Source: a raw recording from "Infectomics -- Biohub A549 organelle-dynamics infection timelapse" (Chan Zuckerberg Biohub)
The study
Live A549 human lung adenocarcinoma cells carrying fluorescent reporters are imaged in 3D over time on Mantis, a label-free and light-sheet fluorescence microscope. With this marker the archive holds 6 uninfected fields (one well) and 30 fields labelled dengue virus, MOI 5 (five wells).

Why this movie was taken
It is one of many fields in a survey of organelles during infection, not chosen for what it shows; it is labelled dengue, MOI 5, well D4. Left: fluorescence, green = SEC61B (endoplasmic reticulum), magenta = pAL40 (viral infection reporter). The record does not explain pAL40; from general knowledge, such sensors are anchored in the endoplasmic reticulum and move into the nucleus once the viral protease cuts them. Right: label-free phase of the same field, one plane. 67 frames, 30 min apart, 3 to 36 h after infection (taking the archive's 'hours post perturbation' as the first frame); 0.227 µm per pixel. The fluorescence is a projection that may not span the cells' whole depth, shown with gamma 0.7 and fixed contrast; the brightest parts can saturate. No correction for bleaching, drift or focus. Row C wells, including the uninfected control, look unlike row D whatever their label, so comparison is uncertain.
Question the movie can be used to ask: what happens, if anything, to the reporter's location, the endoplasmic reticulum and the cells' shape and number over this period, and when?

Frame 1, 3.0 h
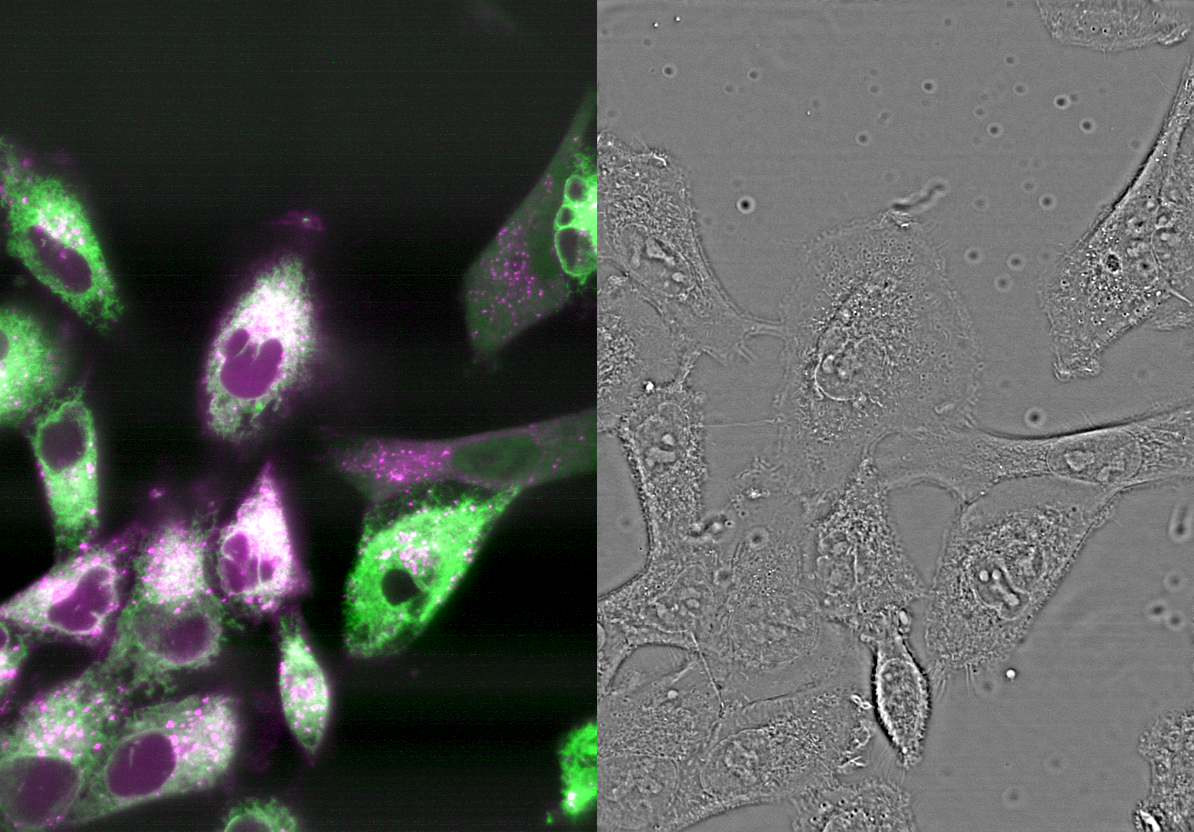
These A549 cells carry two reporters on one membrane system. SEC61B, a subunit of the translocon through which new proteins enter the endoplasmic reticulum (ER), marks a network continuous with the nuclear envelope. Dengue translates its polyprotein at this membrane, cuts it partly with its NS2B-NS3 protease, and remodels the ER into replication sites. If pAL40 is the usual kind of ER-anchored sensor, protease activity should release its fluorescent part into the nucleus, so the experiment asks whether and when that happens, and what becomes of the ER and the cell.

At 3 h the cells look healthy: most are spread and attached, with thin margins, fine protrusions and distinct nucleoli in phase, and one slender cell is more compact. SEC61B forms dense perinuclear ER thinning to a peripheral network, and it lines deep clefts in several lobed nuclei. pAL40 overlaps this ER and also sits in puncta, possibly lysosomes or reporter aggregates. Several nuclei already contain diffuse pAL40, mostly in cells expressing it strongly, while a SEC61B-bright cell has a dark nucleus. Viral protease is normally scarce this early, so this is probably baseline leakage or uninduced cleavage; infection must be judged by change within each cell.

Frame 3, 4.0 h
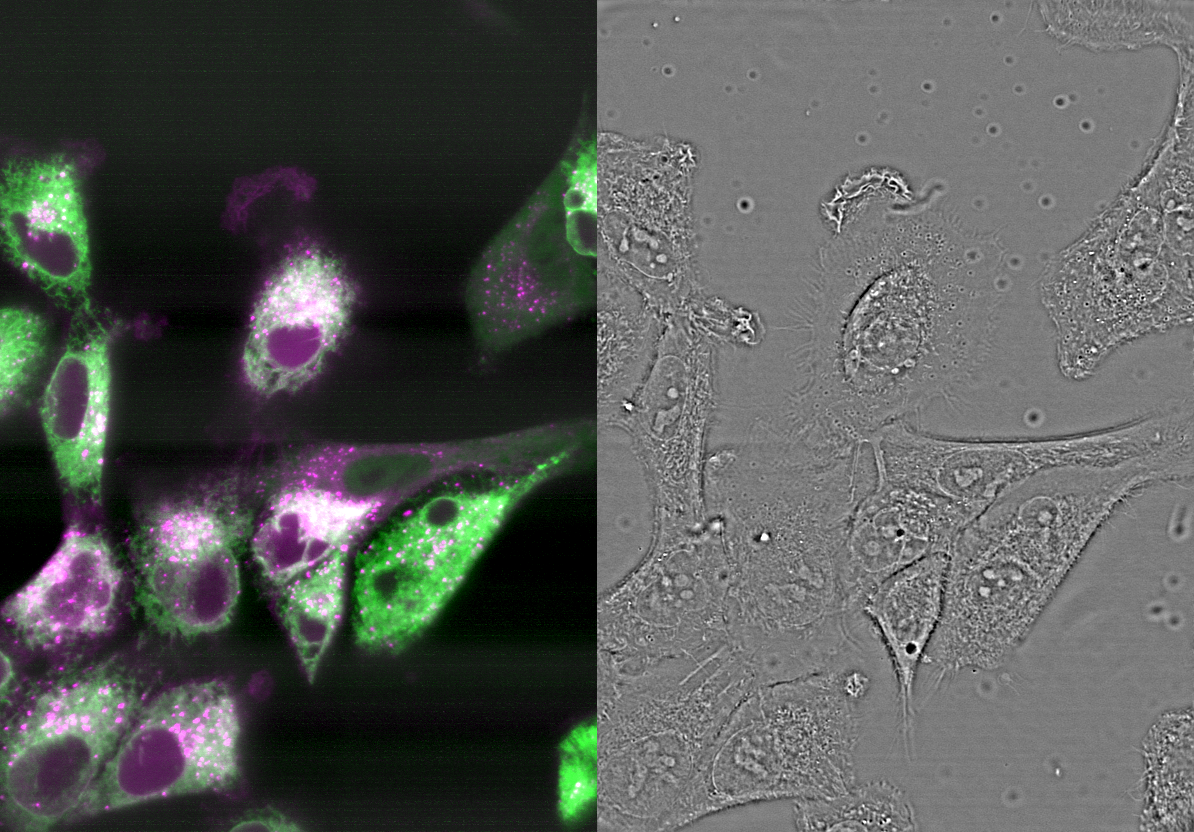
The cells spend this hour migrating and reshaping, with no sign yet of a viral response. The broad cell near the middle throws up a membrane ruffle that appears at its side by 3.5 h and at its upper edge by 4 h, probably driven by actin. Its lamella ends the hour fringed with fine radial fibres. The compact slender cell moves up against its lobed neighbour and flattens, drawing out a thin tail, so it was probably still spreading or migrating rather than dying.

The ruffles carry faint pAL40 but almost no SEC61B, so some reporter lies outside the ER, either in the cytosol or at the plasma membrane. A soluble pool could also account for the early nuclear signal, which favours baseline leakage, though these images cannot exclude cleavage. Nuclear pAL40 does not rise consistently within cells. The ER remains reticular and bends with the cells, while the broad cell's lobed nucleus takes on a simpler outline, through deformation or a different view in depth.

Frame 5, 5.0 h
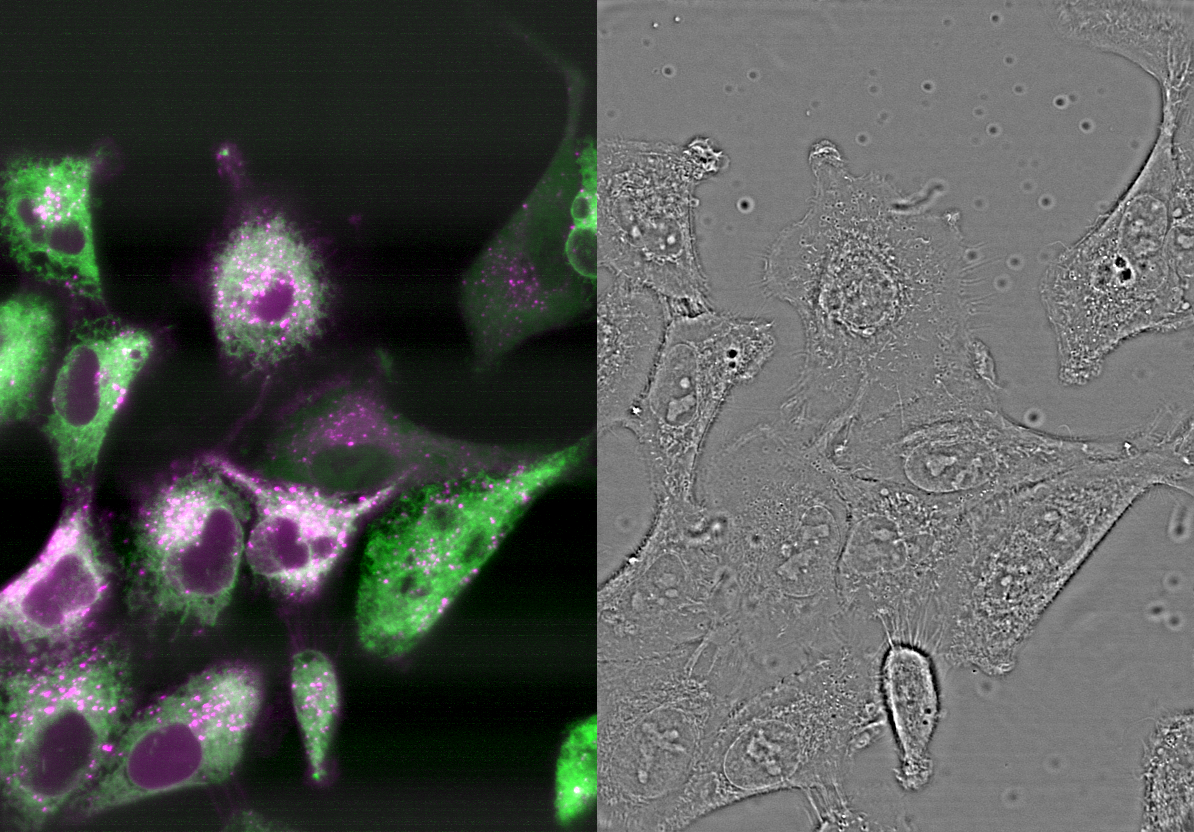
The cells are still moving and probably engulfing fluid, with no clear viral response. The slender cell moves away from its lobed neighbour: its pointed end carries a ruffle at 4.5 h, and by 5 h its rear has pulled in, leaving retraction fibres. The "tail" I noted at 4 h was therefore its advancing front.

The elongated cell at the left extends a pAL40-bearing ruffle at 4.5 h. By 5 h that ruffle is gone and small vacuoles sit in the same corner, opposite in phase contrast to the dense nucleoli and so probably fluid-filled; at least one is a hole in the ER. This sequence suggests ruffles closing into macropinosomes, a normal activity that need not involve virus.

The broad cell loses its ruffle, then pushes out a narrow protrusion. Its ER now surrounds the nucleus more evenly and its pAL40 puncta look more distinct, perhaps because it flattened or changed depth. Nuclear pAL40 shows no consistent rise, and the ER stays reticular.

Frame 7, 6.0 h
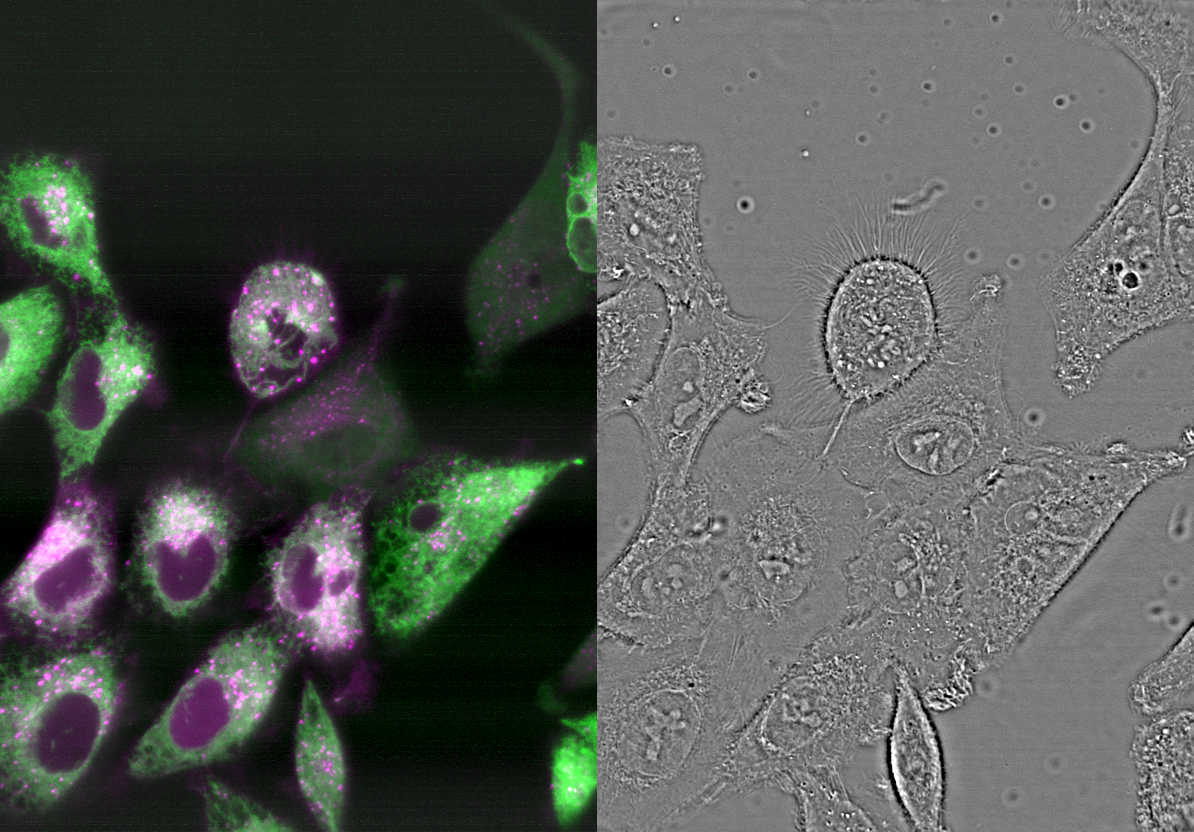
The broad cell is entering mitosis. It is still spread with an enclosed nucleus at 5.5 h, but by 6 h it has rounded into a smooth dome, leaving radial retraction fibres that still tie it to its former footprint. Its nuclear outline is gone and SEC61B fills the cell around an irregular central gap, as expected if the envelope has broken down and condensed chromosomes exclude the ER. Curved membrane sheets lie along one edge. The cell probably is in prometaphase: the smooth, unblebbed outline argues against apoptosis, though division would settle it. Its nuclear pAL40 has lost its compartment and apparently mixed with the cytoplasm, so this redistribution says nothing about viral protease.

The dim neighbour extends a protrusion beside the rounded cell. The elongated left-hand cell's ER hole has closed and it ruffles again, consistent with transient macropinocytosis. Elsewhere nuclear pAL40 shows no consistent rise, and the ER remains reticular.

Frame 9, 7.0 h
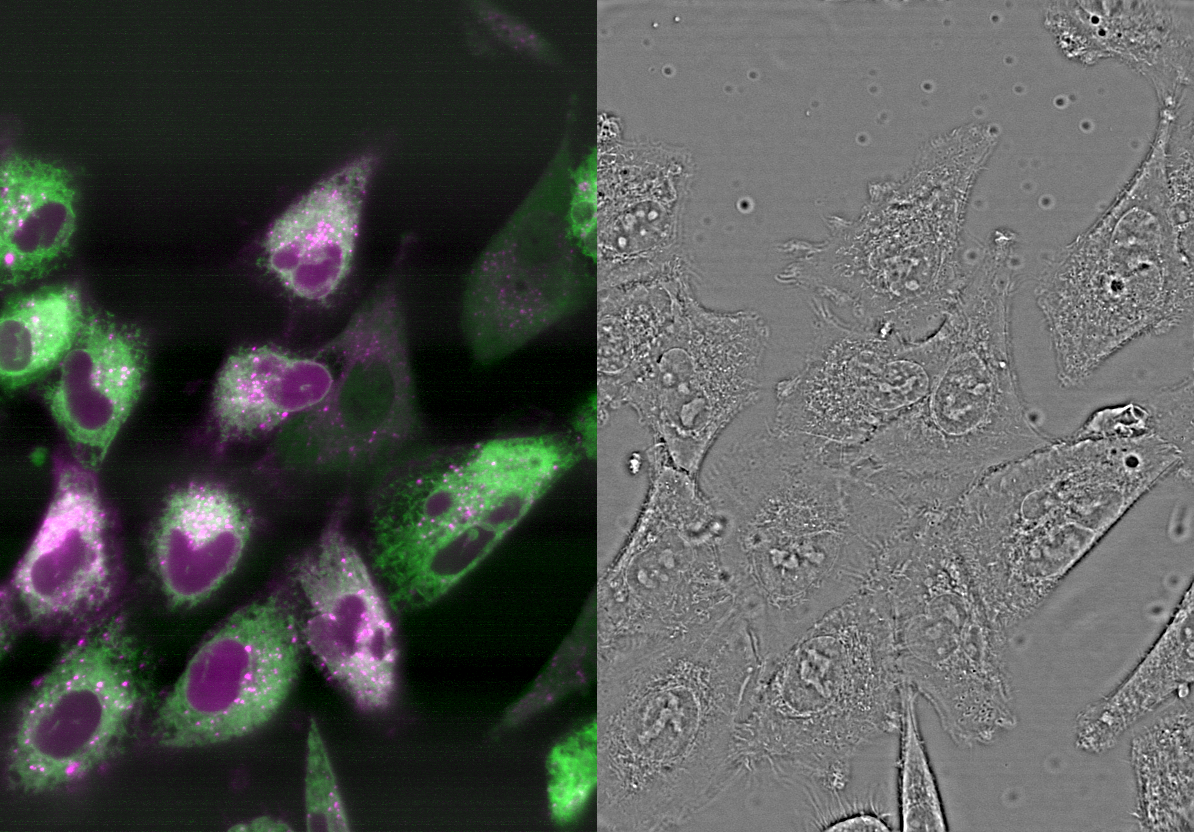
The broad cell has completed division, confirming the mitosis inferred at 6 h. By 6.5 h two separated daughters are already flattening, each with a small, curved nucleus; by 7 h both nuclei are larger and SEC61B outlines their envelopes, one of them lobed. The upper daughter raises a pAL40-bearing ruffle at 6.5 h, then spreads into a pointed shape. pAL40 puncta cluster beside the nuclei just after division and then loosen, as lysosomes or other perinuclear vesicles might.

Both new nuclei contain diffuse pAL40 by 7 h. Probably a soluble pool already present before mitosis is imported as the envelopes reform, so nuclear signal here need not mean new cleavage.

A SEC61B-bright cell at the left edge rounds at 6.5 h and has respread by 7 h; because it is cut off, I cannot tell retraction from division. The large SEC61B-bright cell gains a vacuole beside its ruffle, probably a macropinosome. Other nuclei show no consistent pAL40 rise, and the ER remains reticular.

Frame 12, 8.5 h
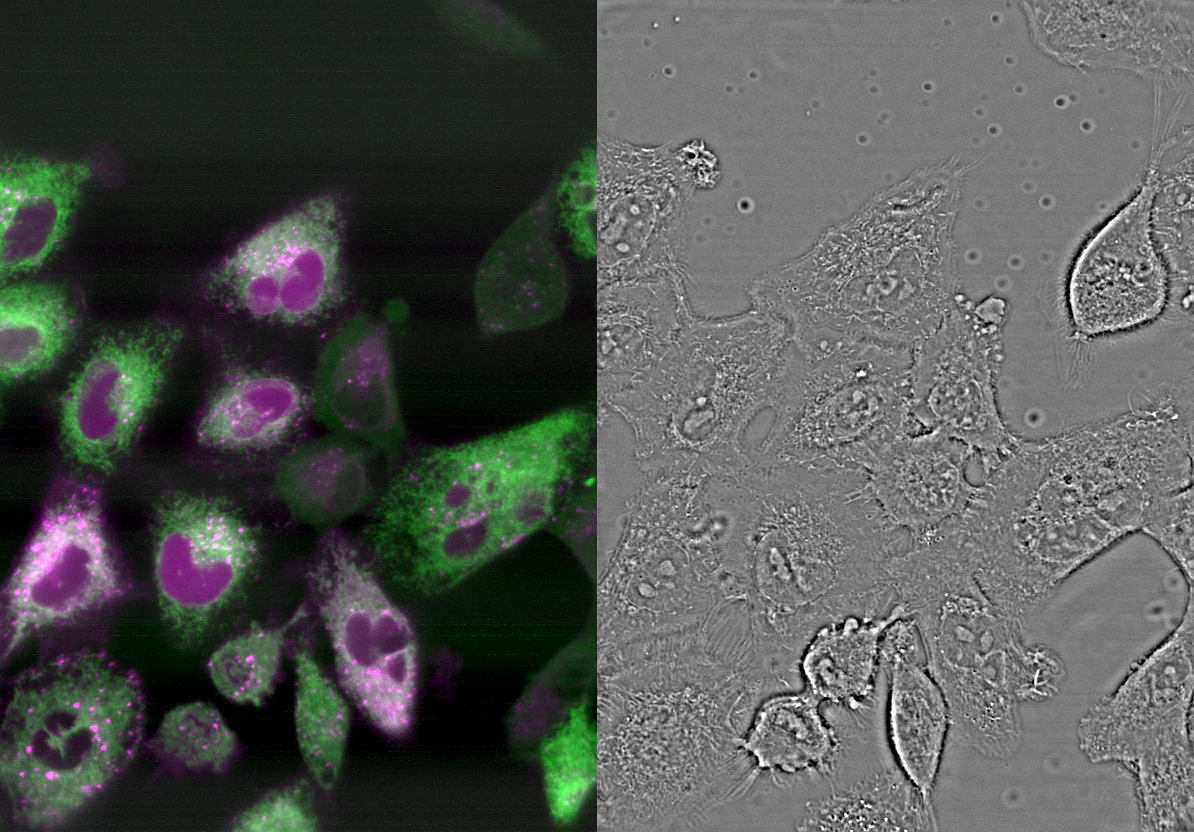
Several of these A549 cells are now cycling through mitosis, while the first non-dividing cells begin to move pAL40 into the nucleus. The dim cell has already lost its nucleoli in phase at 7.5 h while still spread, is two rounded, joined daughters by 8 h, and has respread as two cells by 8.5 h. The lower SEC61B-positive cell elongates with a scalloped nucleus at 8 h, then appears as two small, blebbing daughters at 8.5 h; such cortical blebs are common around cytokinesis and need not mean death. Its strong nuclear pAL40 has dispersed, leaving puncta beside the daughters' re-forming nuclei.

The bottom-left cell is probably in prometaphase: its smooth nucleus has become a rosette of ER-excluding gaps with SEC61B strands between them. The dim cell at the upper right retracts into a teardrop at 8.5 h, possibly mitotic rounding, but unproven.

Without dividing, the elongated left-hand cell's nucleus gains about two-fifths in pAL40 since 7 h, and the central cell's about a quarter, while pAL40 over their ER falls. The steps are small and depth could contribute, but gain in the nucleus with loss from the ER is what protease release would do. Dengue has not blocked these divisions, and the interphase ER stays reticular.

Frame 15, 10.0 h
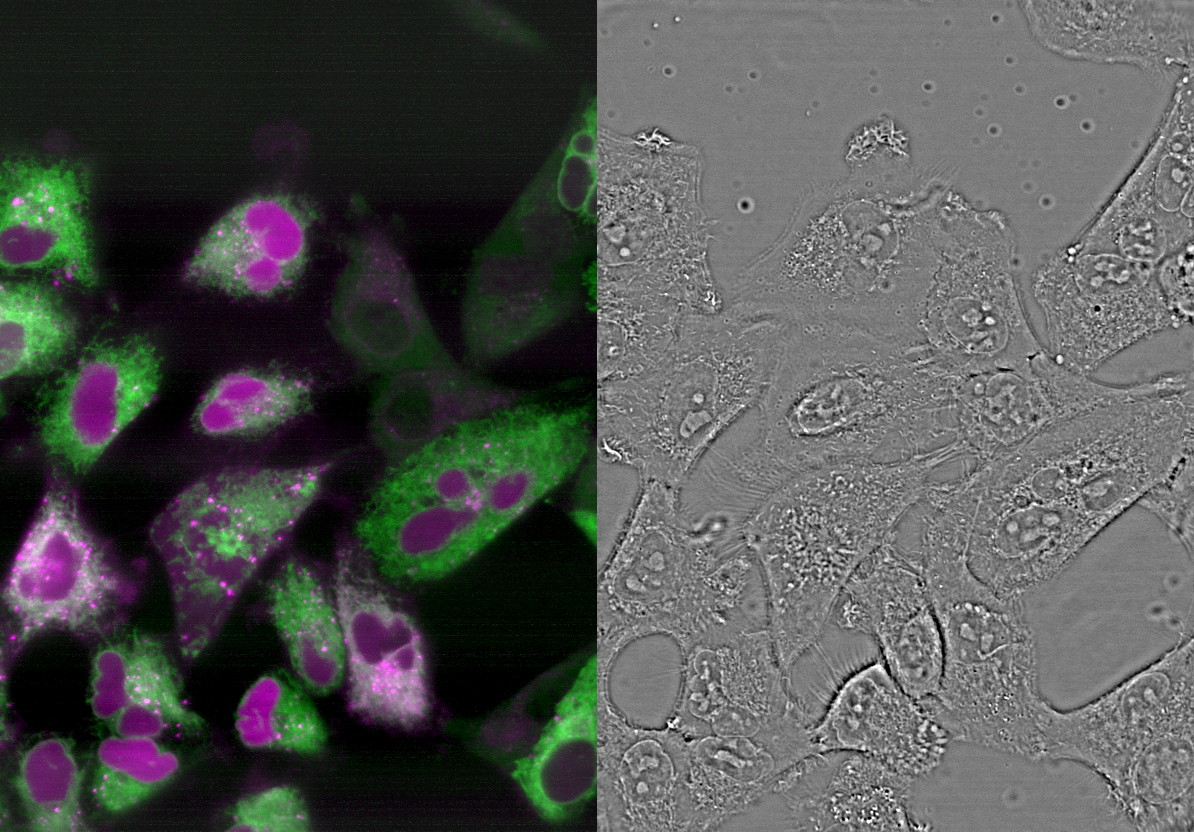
PAL40 is now moving into nuclei in cells that do not divide, alongside continuing mitosis. The elongated left-hand cell's nucleus brightens by about half between 8.5 and 10 h while pAL40 over its ER roughly halves, and nuclei of the first two daughters brighten too. The loss from one compartment and gain in the other fits viral protease freeing the reporter. Timing fits as well: an ER-anchored dengue sensor in U2OS cells began to move at about 8 h, with no rise in mock cells (PMC9640912).

The central cell's nucleus gains pAL40 as it swells and rounds through 9.5 h; by 10 h its envelope has broken down while the cell is still spread. SEC61B forms irregular central membranes, and diffuse pAL40 floods even margins with little ER, direct support for a soluble nuclear pool.

The two blebbing daughters respread by 9 h with strongly pAL40-filled nuclei, ruling out death. The bottom-left prometaphase cell becomes two small round daughters at 9 h, which spread and rebuild lobed nuclei by 9.5 h. The upper-right teardrop broadens at 9 h and apparently holds two nuclei by 10 h, so its rounding was probably mitotic. The two cells with the most pAL40 over their ER have not visibly shifted, and interphase ER remains reticular.

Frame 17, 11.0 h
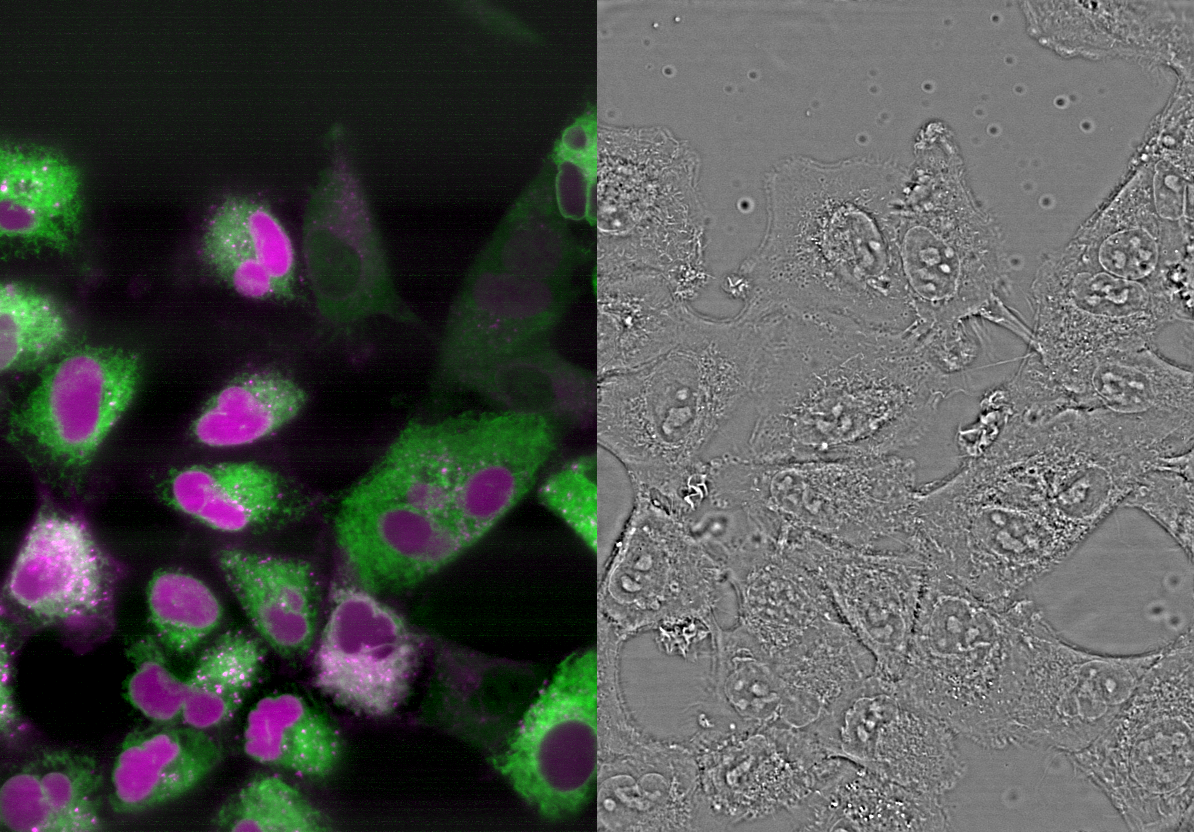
PAL40 is leaving the ER for the nucleus across much of the field: by 11 h roughly half of the reporter signal lies in nuclei, and the elongated left-hand cell, which has not divided, shows a bright nucleus over ER that is now mostly SEC61B. Protease release is the likeliest cause, though the pre-existing nuclear pool and changing expression blur its start.

The central cell completes mitosis, and its pAL40 returns to the nucleus almost as fast as the envelopes re-form. By 10.5 h it has become two small, rounded daughters, still touching, in which diffuse pAL40 is weak and no nucleus stands out, though puncta remain. By 11 h both have flattened, SEC61B surrounds new nuclei and diffuse pAL40 fills them, one lobed and the other oval. Recovery within 30 minutes fits nuclear import of a pool released at mitosis better than a new burst of cleavage.

The two dim daughters pull apart, leaving taut fibres, and the upper one draws out a ruffled tip; both keep dark nuclei. The large dim cell at the upper right, by contrast, now shows faint pAL40 in its two nuclei. Two cells still hold much pAL40 over their ER, so the change is not synchronous. Interphase ER stays reticular.

